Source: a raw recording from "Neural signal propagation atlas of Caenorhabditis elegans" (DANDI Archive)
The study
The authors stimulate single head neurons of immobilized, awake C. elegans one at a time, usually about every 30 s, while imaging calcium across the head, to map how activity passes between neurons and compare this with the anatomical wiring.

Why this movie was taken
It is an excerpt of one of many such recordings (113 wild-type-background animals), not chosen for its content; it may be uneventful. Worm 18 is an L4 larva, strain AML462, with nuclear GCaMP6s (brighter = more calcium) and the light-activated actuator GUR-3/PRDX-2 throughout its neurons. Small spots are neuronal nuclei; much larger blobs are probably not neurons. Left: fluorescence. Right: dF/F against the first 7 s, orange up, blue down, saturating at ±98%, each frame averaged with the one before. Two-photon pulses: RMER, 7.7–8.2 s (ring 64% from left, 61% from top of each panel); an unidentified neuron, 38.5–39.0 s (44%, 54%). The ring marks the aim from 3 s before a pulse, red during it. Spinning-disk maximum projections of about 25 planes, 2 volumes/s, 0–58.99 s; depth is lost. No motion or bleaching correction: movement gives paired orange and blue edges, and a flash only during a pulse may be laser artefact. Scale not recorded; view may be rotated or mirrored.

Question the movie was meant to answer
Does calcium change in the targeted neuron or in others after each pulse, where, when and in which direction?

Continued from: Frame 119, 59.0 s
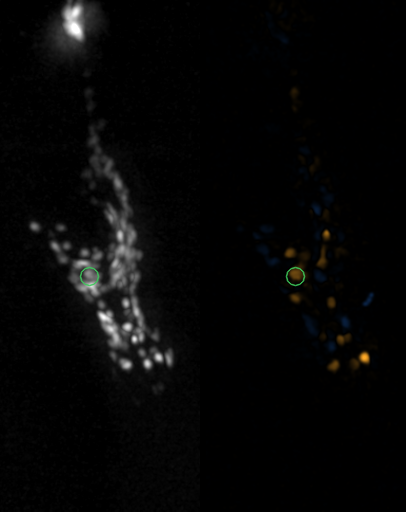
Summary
Head neurons of this immobilized L4 worm signal mainly by graded depolarization. GUR-3/PRDX-2 turns light into depolarizing current, calcium probably enters through voltage-gated channels, and nuclear GCaMP6s reports it with a delay. Before the first pulse, nearly all neurons sat close to baseline. RMER showed a flash confined to its pulse volume (8.0 s), probably laser light. The nucleus in its ring, probably RMER, then rose slowly from about 12 s, peaked near 22 s at about 2.4 times its resting brightness, declined from about 26 s and was close to rest by 55 s. A separate nucleus touching it on the nerve-ring side brightened later. The second target flashed at 39.0 s, was back at rest at 39.5 s, started up at 40.0 s and had tripled in brightness by 41.0 s. It peaked near 46 s, at about 3.6 times rest, and declined from about 47–48 s, although its dF/F display stayed saturated through 52.5 s. About a quarter of the rise remained at 59.0 s. Several other nuclei rose in the last 20 s, some starting before the second pulse and some only after it.

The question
The movie answers this partly. For the second target the answer is clear: calcium rises from about 1 s after the laser goes off (40.0–41.0 s), stays high and is recovering by 59.0 s. RMER's rise is probable but late, starting about 4 s after its pulse, so spontaneous activity could explain it; in another worm of the dataset VB2 and OLQV also flash and then rise seconds later. For other neurons the answer is unresolved, but there are candidates. Three nuclei were quiet through the second pulse and then rose: an outer one near the nose (from about 42 s), an inner one on the strand toward the cord (from about 42–43 s) and one just behind the target (from about 45 s). Others, including the outer strand nucleus and RMER's neighbour, had begun rising by about 35 s, so the network was also drifting up on its own. No convincing inhibition appears; low patches were brief, already present or paired with increases. One trial per target cannot prove or exclude transmission.

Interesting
1. The two targets differ in timing: RMER built up over about 10 s, whereas the second target rose steeply within about 2 s. Excitability, actuator level or aim could differ, or RMER's rise may not be evoked; RME neurons take part in slow brain-wide activity [PMC13661047]. Confidence in the difference is high, in any cause low. Repeated pulses, sham pulses and actuator-free controls would test this.

2. The second target stayed high for over 10 s after a 0.5 s pulse. Lingering actuator current, a plateau-like depolarization or recurrent input could sustain it; slow GCaMP6s decay probably contributes. I am confident it persists, not why. Voltage recording, and repeating the pulse in *unc-13* or *unc-31* mutants, would separate these.

3. The second pulse was followed by more activity than the first: of 63 nuclei followed, one (RMER) was up by more than 30% at 6–10 s after the first pulse and seven, counting the target, after the second. The inner strand nucleus and the outer nose nucleus both roughly doubled or more with delays of 3–4 s, as slow or extrasynaptic relay might give. Confidence that these two carry real calcium is moderate to high; a causal link to the pulse is uncertain, because other nuclei began beforehand. NeuroPAL identification, motion-corrected tracking and many randomized pulses would test it.

